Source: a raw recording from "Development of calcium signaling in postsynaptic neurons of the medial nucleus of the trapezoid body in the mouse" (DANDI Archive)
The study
The MNTB is an auditory brainstem relay of glycinergic neurons, each driven by a giant glutamatergic synapse, the calyx of Held. The authors imaged calcium in slices from mice aged one day to three weeks, spanning hearing onset (about day 12), while giving transmitter receptor agonists or trains of electrical stimuli, to ask how receptor-mediated calcium signalling changes with age.

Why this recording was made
It is one of many, across ages and agonists; nobody selected it for what it shows. AMPA, agonist of AMPA-type glutamate receptors, was applied to a slice from a female mouse at postnatal day 13. Application time and dose are not stored. Widefield GCaMP fluorescence (brighter when calcium rises). Left: fluorescence, not bleach-corrected. Right: change from each pixel's first 40 s, roughly bleach-corrected; dark grey is none, black -5.7%, white +17.1%. That correction uses fading up to the last 40 s, so slow or lasting changes are unreliable. Motion is uncorrected: paired light and dark edges suggest movement, slowly darkening cells may be bleaching, and bands or uniform shifts may be optical. 100 frames, every second raw frame, about 6 s apart, 0 to 594.8 s; pixels binned 4x4. Scale not recorded; orientation may be rotated or mirrored. No structures are labelled.

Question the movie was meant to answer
Does fluorescence in MNTB cells change during a recording with AMPA application at this age, and if so when, where and for how long?

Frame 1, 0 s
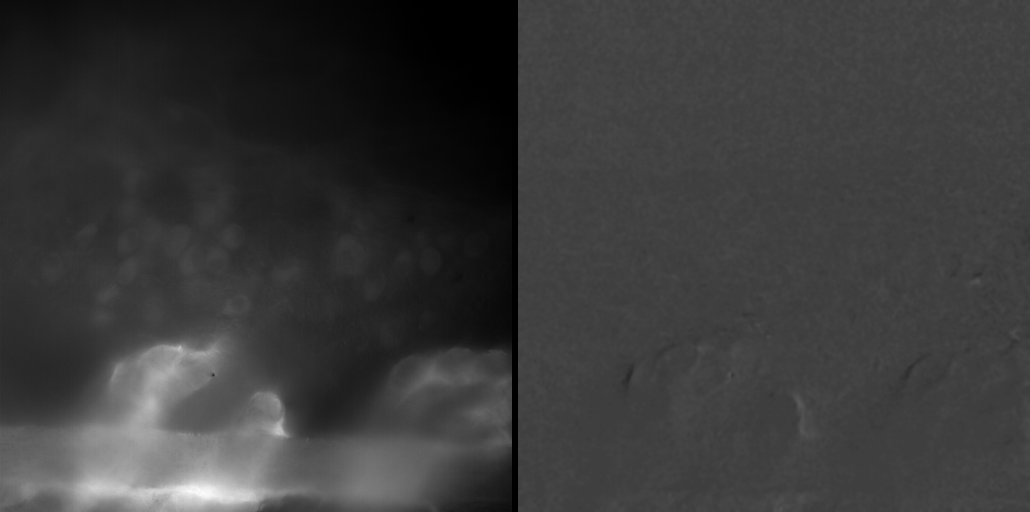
The cells of interest are probably the dozen or more dim, rounded bodies clustered in mid-field, whose size relative to one another and grouping fit MNTB principal neurons, though nothing labels them. In the intact circuit, each principal neuron is driven by one calyx of Held: glutamate opens AMPA receptors on the soma, the cell depolarises and fires, and it releases glycine onto its own targets. Calcium can then enter through voltage-gated channels, and directly through any AMPA receptors lacking edited GluA2. Bath agonist bypasses the calyx's brief, precise release and activates receptors on all exposed cells, possibly including glia. At P13, just after hearing onset, the test is how strongly this route still raises somatic calcium, and how well pumps, exchangers and buffers clear it.

For now the neurons appear to be at rest. Their GCaMP glow is weak, and in the change map no soma stands out from the surrounding neuropil, so there is no sign of a synchronised calcium rise. This frame belongs to its own baseline, so it cannot reveal steady calcium levels. The much brighter folded material and band beside the cluster are probably tissue edge, membranes or a slice holder; their paired light and dark borders indicate slight movement, not signalling.

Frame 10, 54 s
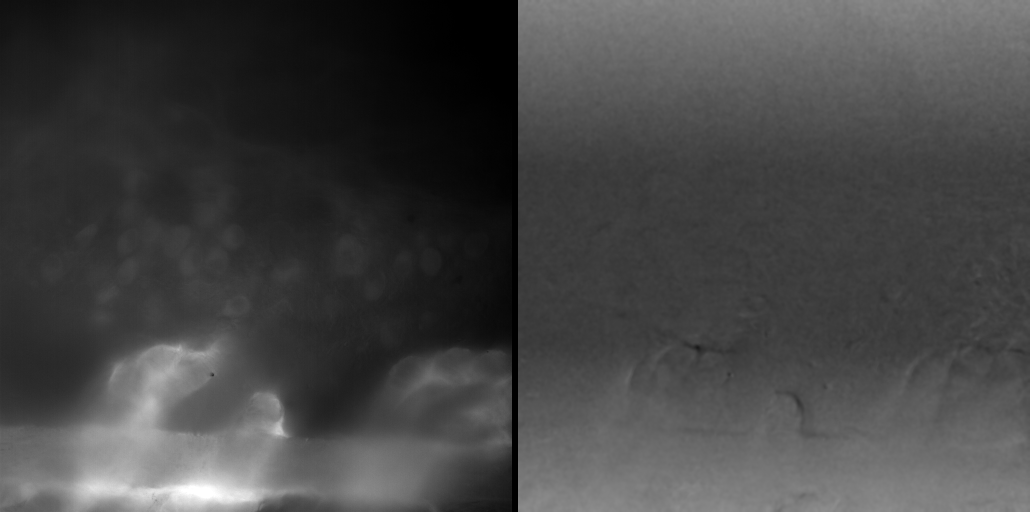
The presumed MNTB neurons still show no calcium response: in the change map, no soma in the cluster rises above its surrounding neuropil through 54 s. AMPA has probably not reached them yet, or it opens too few receptors to lift GCaMP visibly. Because bath agonist usually holds receptors open for many seconds, a strong response should span several of these samples, although a single brief spike burst could fall between them.

The broad brightening on either side of the cluster is unlikely to be signalling. It forms straight bands that cross cells, bright folds and nearly empty background alike, and a similar band came and went at 12 s, which points to uneven illumination or readout. The tissue is also shifting slightly: the folds regain paired light and dark borders, partly reversed from the start, and similar fine relief appears around cells at one side of the field. Drift or a focus change explains that better than calcium entry, which should fill whole somata.

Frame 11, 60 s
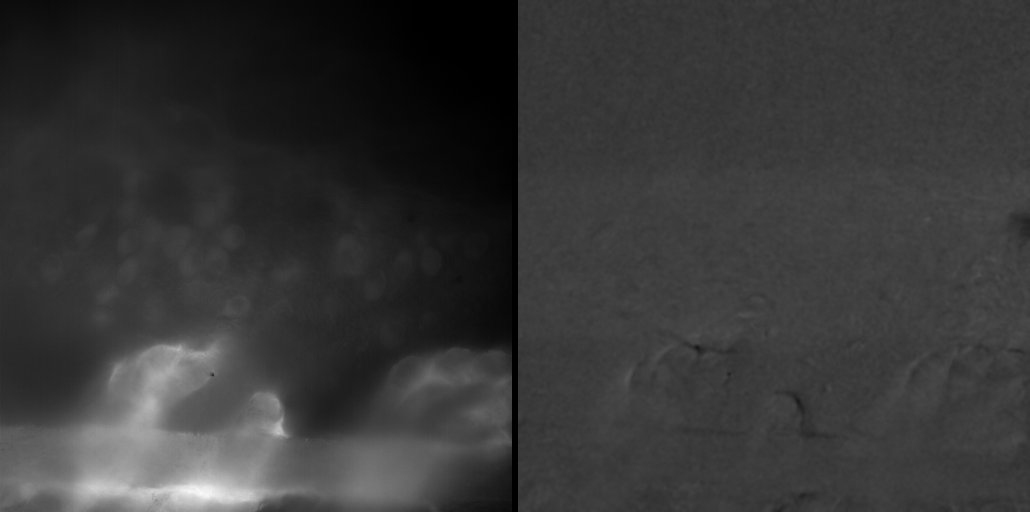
The presumed MNTB neurons remain without a visible calcium response at 60 s. With the bands gone, the change map is nearly flat across the cluster, and no soma fills in above its neuropil, so this is a cleaner negative than at 54 s. Either AMPA has not yet reached these cells, or any depolarisation is still too weak to open enough calcium channels for GCaMP to report.

The bands vanished within one sample across cells and empty background alike, which strengthens the optical reading. The paired borders on the folds, and around one rounded cell close to them, outlast the bands, so the tissue has probably settled into a slightly shifted position or focus. That offset will leave edge relief around somata, so a real response must brighten a whole cell body. A dark patch new at the field's edge matches no visible soma and is too brief so far to interpret.

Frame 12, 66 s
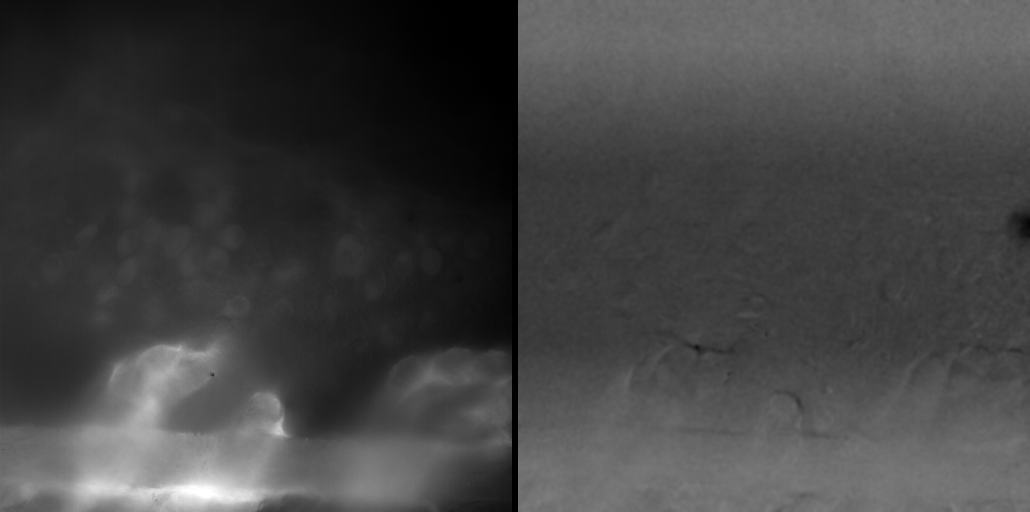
The presumed MNTB neurons still show no calcium response at 66 s: somata in the cluster remain level with their surrounding neuropil, with only thin edge relief around a few of them. If AMPA has reached these cells, it has not yet driven enough calcium entry, through voltage-gated channels or AMPA receptors, for GCaMP to report. The recording cannot separate that from agonist that has not arrived.

The straight bright bands have returned on both sides of the cluster, crossing nearly empty background and folds alike while the cells between them stay flat. This third appearance supports the optical reading. Relief on the folds keeps the same polarity as at 60 s, so the slight displacement persists.

The dark patch at the field's edge has now lasted two samples and deepened. It still matches no visible soma, so something blocking light, such as drifting debris, is more likely than a fall in calcium.

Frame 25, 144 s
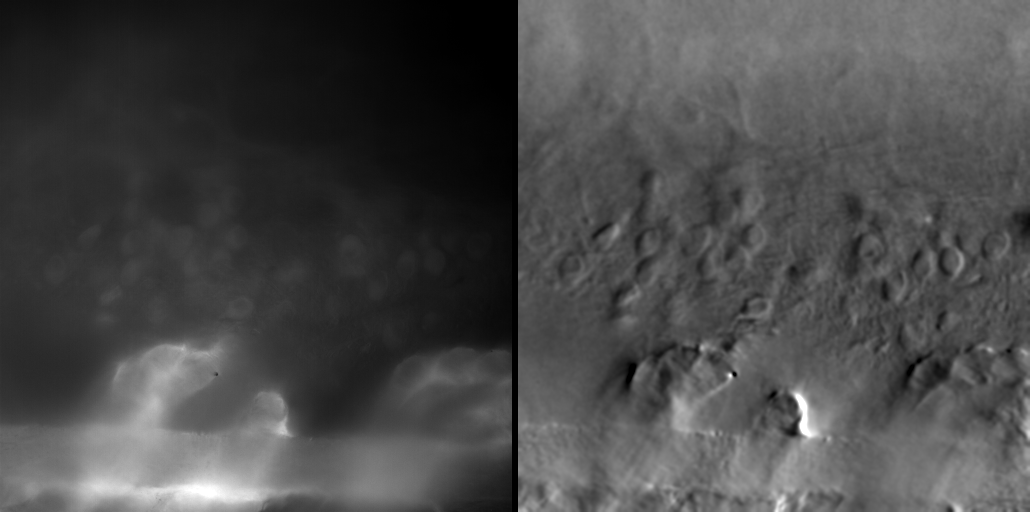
The presumed MNTB neurons still show no calcium response by 144 s, but the tissue around them is moving. Faint relief is already present around several somata by 84 s, and from about 90 s the whole cluster slides steadily, reaching roughly a sixth of a soma diameter by 144 s with no sign of levelling off. Most somata therefore show unequal light and dark rims rather than filled cell bodies, and the folds and a small dark speck shift the same way. A calcium rise should brighten the cytoplasm of whole somata and would not move the folds. Followed along this shift, no soma rises clearly above its own neuropil, so the negative still holds despite the stronger edges.

The cause of the movement is unknown. Changed bath flow during drug delivery is possible; so is swelling, since prolonged AMPA receptor opening can draw in sodium, chloride and water. Neither can be used to date AMPA's arrival.

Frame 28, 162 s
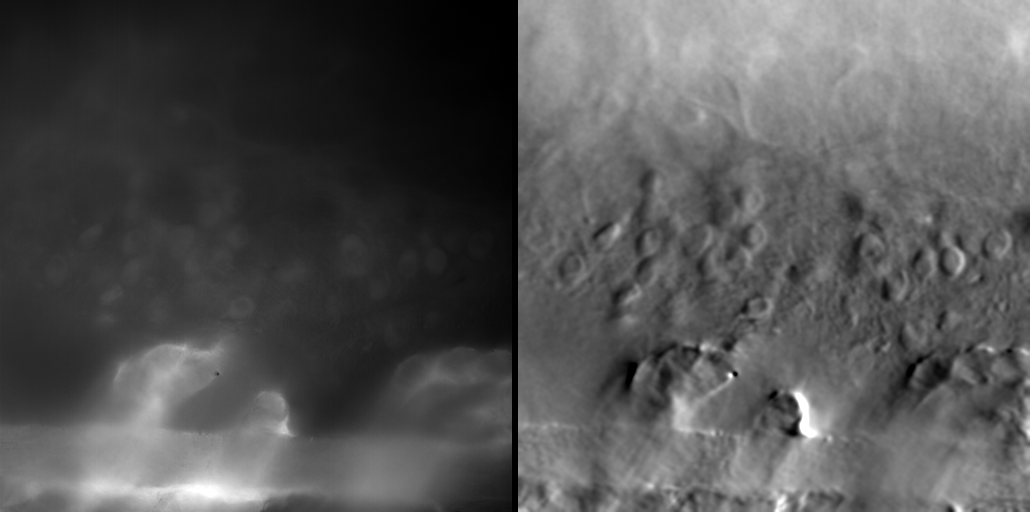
Tissue beyond the cluster, on the side away from the folds, may be starting a calcium rise, and one presumed MNTB soma may be joining it: the first plausible responses to AMPA so far. The change map there is nearly steady through 150 s, lifts by 156 s and is clearly brighter at 162 s, strongest farthest from the folds and fading toward the somata. Unlike the earlier straight bands, this brightening is patchy, builds over successive samples and largely spares the folds. AMPA receptors on dendrites or out-of-focus neurons could be depolarising them and letting calcium in, with glia possibly contributing; agonist arriving from that side would fit the gradient.

The region is very dim, however, so a little added stray light or a focus change would also give a large fractional rise. Most somata still show only the rims of the continuing displacement. Followed through that shift, one soma near the cluster's far edge lifts about 1% above its neuropil between 156 and 162 s, which is small but well beyond its earlier scatter. If agonist is reaching the cluster, more whole cell bodies should follow.

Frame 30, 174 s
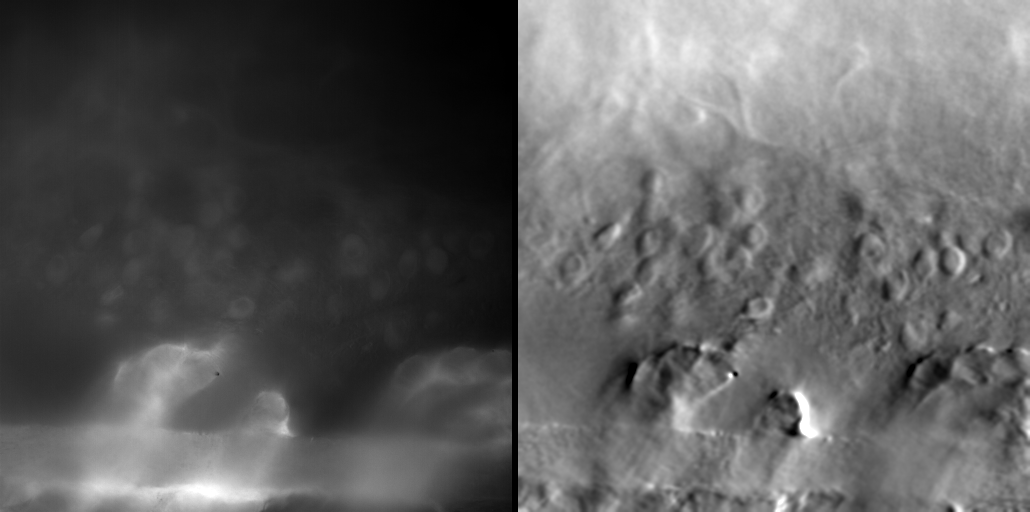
The calcium-like rise beyond the cluster keeps building and now reaches across the presumed MNTB neurons: fluorescence of the neuropil between them has roughly doubled its gain since 162 s, to nearly 3%. The haze is still cloudy and strongest beyond the cluster, with part of its near border along a thin, curved line, perhaps a process or vessel. It adds two to three times more light there than over nearly empty background. That local excess favours GCaMP in out-of-focus dendrites, neurons or glia under sustained AMPA receptor activation; AMPA does raise astrocyte calcium in mouse olfactory bulb slices [PMC5359673]. The weaker, even part over dim background is probably scattered light, and a focus change is not excluded, because the tissue shift has grown to about a quarter of a soma diameter.

Allowing for that shift, a few scattered somata brighten as whole bodies. The soma near the far edge peaks at 168 s, about 2% above its neuropil, and eases by 174 s. The soma nearest the folds and a broad body between the two groups rise by 174 s. The cells are far apart, so calcium entry probably begins where receptors, health or agonist access favour it rather than in a simple sweep.

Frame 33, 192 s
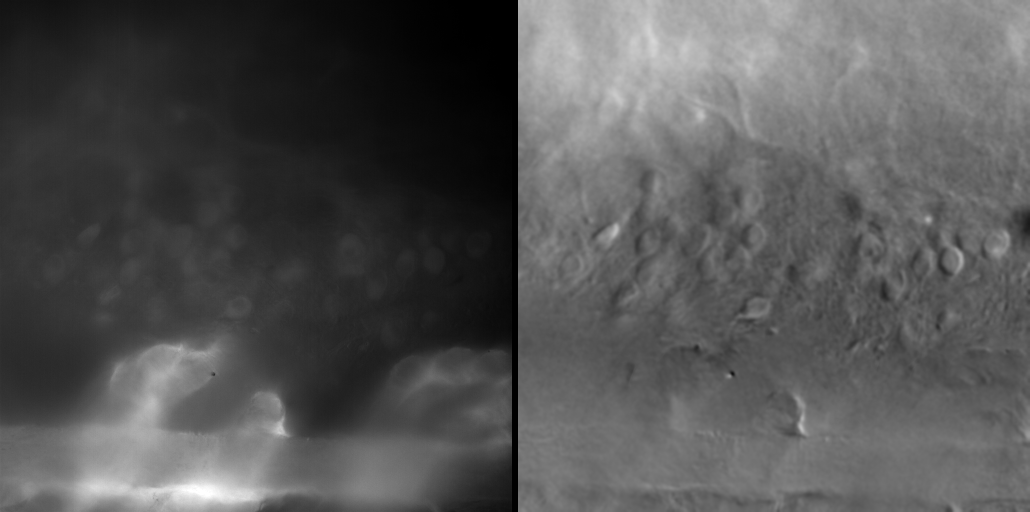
A few presumed MNTB neurons are brightening one after another as the tissue springs back toward its starting position. Relief on the folds eases at 180 s and is nearly gone by 192 s, while the cluster keeps about half of its displacement. Against that relaxation, an elongated cell body at one edge of the cluster fills within a single sample at 192 s, about 2% above its neuropil, and a soma at the opposite edge brightens as a crescent around a darker centre, as expected if GCaMP is excluded from the nucleus. Displacement should be fading, so calcium entry after AMPA receptor depolarisation is the better explanation.

The soma nearest the folds loses its sharp rim as the folds settle, but followed through the movement its whole body stays brighter than its neuropil. It was brightest at about 174-180 s, so its ring was partly a real rise. The soma near the far edge had sunk almost back by 186 s and begins to climb again.

The haze beyond the cluster fades only gradually from its peak near 174 s and outlasts the fold displacement, which makes sideways movement an unlikely cause, though focus and scattered light remain possible.

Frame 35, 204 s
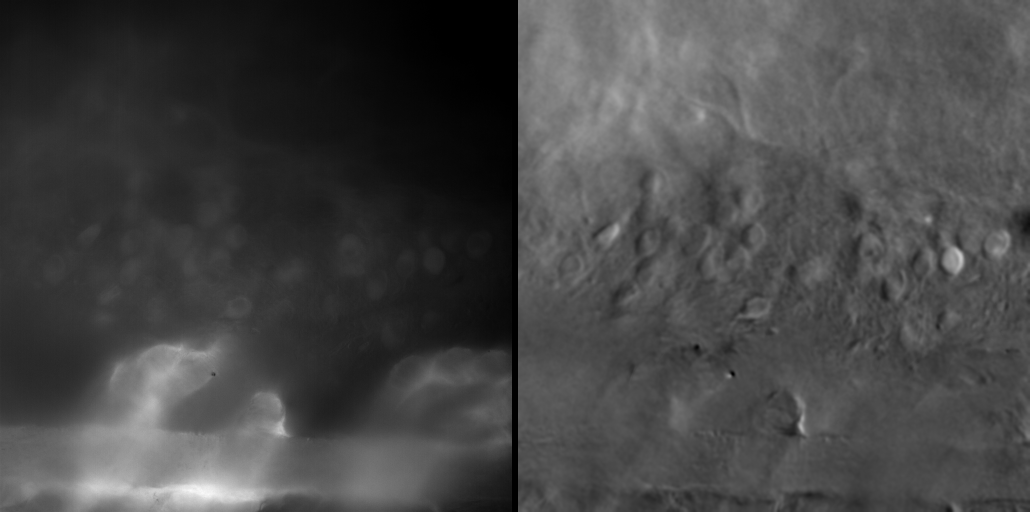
One presumed MNTB neuron near the cluster's far edge is now showing the clearest somatic calcium rise so far. It lightens by 198 s, and by 204 s the whole cell body is filled, nearly 5% above its neuropil, and stands out even in the uncorrected fluorescence. It brightens while the rest of the field dims slightly and the cluster barely moves, so neither movement nor lighting explains it well. Its weaker brightening at 162-174 s had almost subsided, so this is a second and larger rise. Sustained AMPA receptor depolarisation, with calcium entering through voltage-gated channels faster than it is cleared, is plausible, though spontaneous activity or a failing cell could look similar.

Its immediate neighbours keep their rims, so this is not yet a population response. The elongated cell body and the soma at the opposite edge peak at 198 s and are already fading at 204 s. Such brief, staggered rises suggest that cells differ in agonist access, receptor number, firing or clearance.

Much of the haze's abrupt loss at 204 s is a field-wide dip in light; beneath it the haze is declining slowly, as it has since 174 s.

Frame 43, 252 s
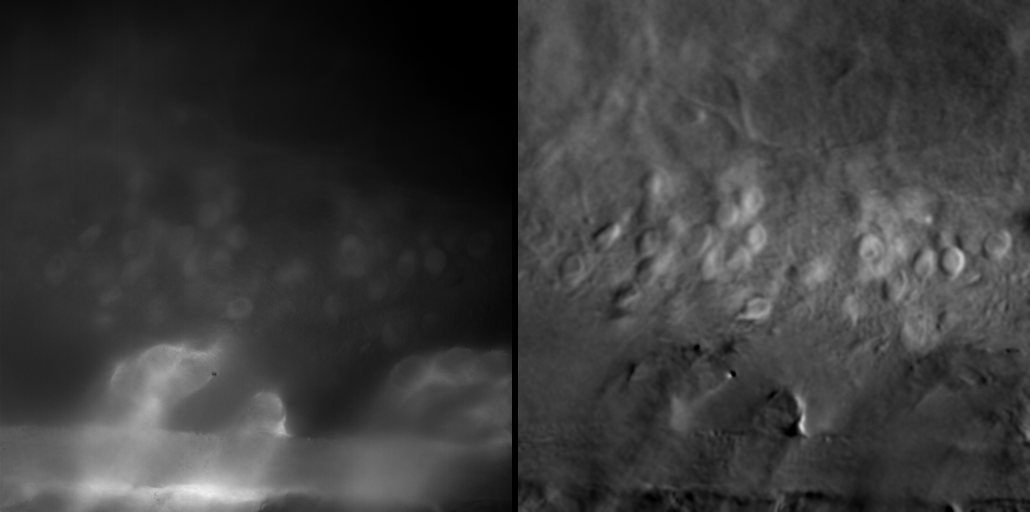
Many presumed MNTB neurons now share a calcium rise, the first population-scale candidate for an AMPA response. Recruitment is staggered: a broad body between the groups lifts by 210-216 s, two groups of somata follow from about 216-222 s, and some of their members start only at 228-240 s. By 252 s about a dozen are raised by roughly 1-3% above their neuropil, while several neighbours stay flat. Followed through the tissue shift, whole cell bodies brighten rather than one side, and nearby cells peak at different times, which shared movement or lighting would not produce. Patches of neuropil beside them brighten too, perhaps dendrites or out-of-focus cells. Sustained depolarisation letting calcium in faster than it is cleared would fit this slow, cell-by-cell climb.

The early-responding soma has eased from its peak at about 210 s but still holds nearly 3% above its neuropil. Its ring-like look comes from the displacement, which partly returns from about 216 s, laid over a body that remains bright.

The haze beyond the cluster keeps declining slowly. Its sudden disappearance at 252 s is not calcium clearance, because the folds and the band beside them darken in the same sample; it says nothing either way about the haze's origin.

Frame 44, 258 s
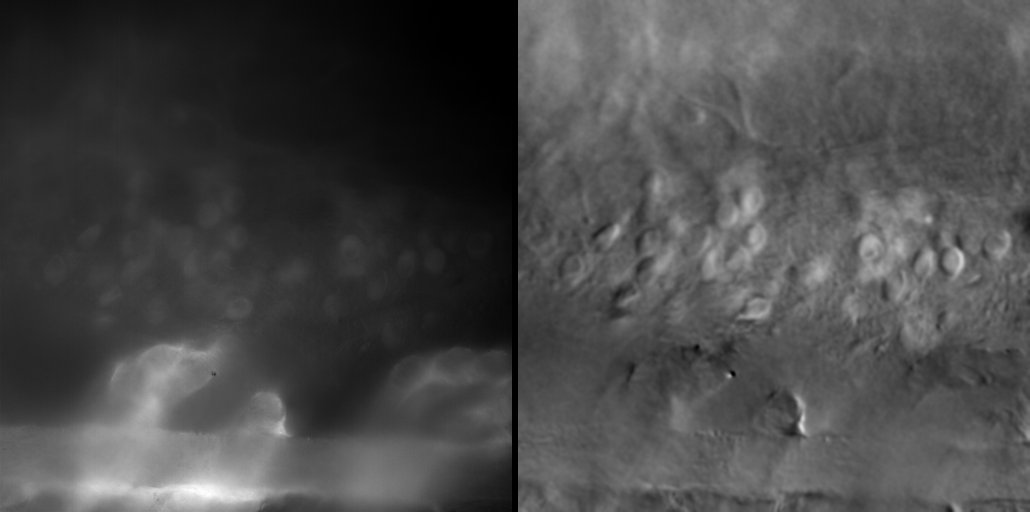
The presumed MNTB neurons as a group remain raised at 258 s, but individual cells are going different ways. Allowing for movement, the early-responding soma and its near neighbour hold about 3% above neuropil and a few cells in the other group are only now reaching their maximum, while others there are already falling, one to about half of its peak. The group response has lasted some 36 s, far longer than one spike burst, and its steady look is the sum of these staggered rises and decays. AMPA receptors desensitise strongly to AMPA, but a small residual current could keep some cells depolarised while others clear their calcium faster. A settled focus shift would not easily move neighbouring cells in opposite directions.

The haze, the folds and the band beside them all lighten within this one sample, reversing the dip at 252 s, while the cluster gains little. This is restored illumination, so it neither supports nor weakens a calcium origin for the haze.

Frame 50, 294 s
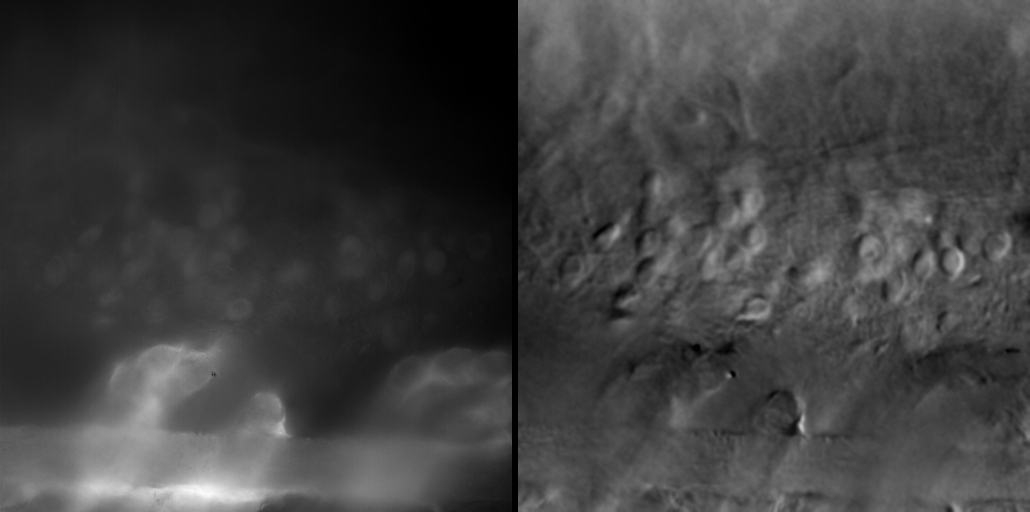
The presumed MNTB neurons are recovering cell by cell, while a shared dimming exaggerates the fade. Between 258 and 294 s several somata in the group farther from the early-responding cell lose a third or more of what remained above their neuropil, and one returns almost to neuropil level. The early-responding soma barely changes, still near 3%, and its near neighbour falls only slightly. Pumps and exchangers may be outpacing calcium entry in the first set as AMPA receptors desensitise or agonist washes away, with entry persisting or clearance failing in the second.

The larger fall in brightness after 270 s is not specific to neurons: neuropil, folds and dim background lose a similar fraction, so falling illumination or bleaching explains most of it.

At 270 s the displacement of folds and cluster briefly eases while the somata stay filled; it then returns as they dim. That makes sideways displacement a poorer explanation for the response. Some signal remains about 72 s after the population rise became visible, so recovery is uneven and incomplete.

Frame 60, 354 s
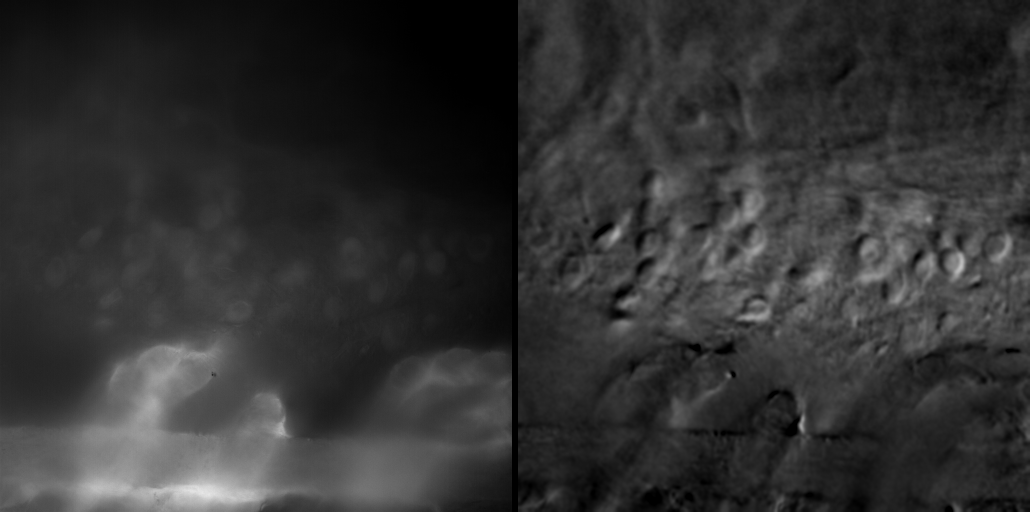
The presumed MNTB neurons separate further into cells that recover and cells that do not. Allowing for movement, the early-responding soma still stands about 3% above its neuropil at 354 s and its neighbour about 2%, over two minutes after they rose, while several somata of the other group keep sinking toward or below neuropil level. No new cell joins. In the persistent cells a small non-desensitising AMPA current, or failing clearance in stressed cells, would have to keep entry close to extrusion. Focus is an increasing alternative.

The cluster is drifting throughout. It slides slowly toward the folds, reaching about a quarter of a soma diameter from its starting position by 354 s, while the folds hold almost still. Its rims look steady only because this drift is slow; they cannot be taken as lasting calcium.

The drop by 354 s is not calcium clearance. Neuropil beyond the cluster, folds and the band beside them darken together within a sample or two, while the somata keep their contrast against their surroundings; dimmer illumination fits better.

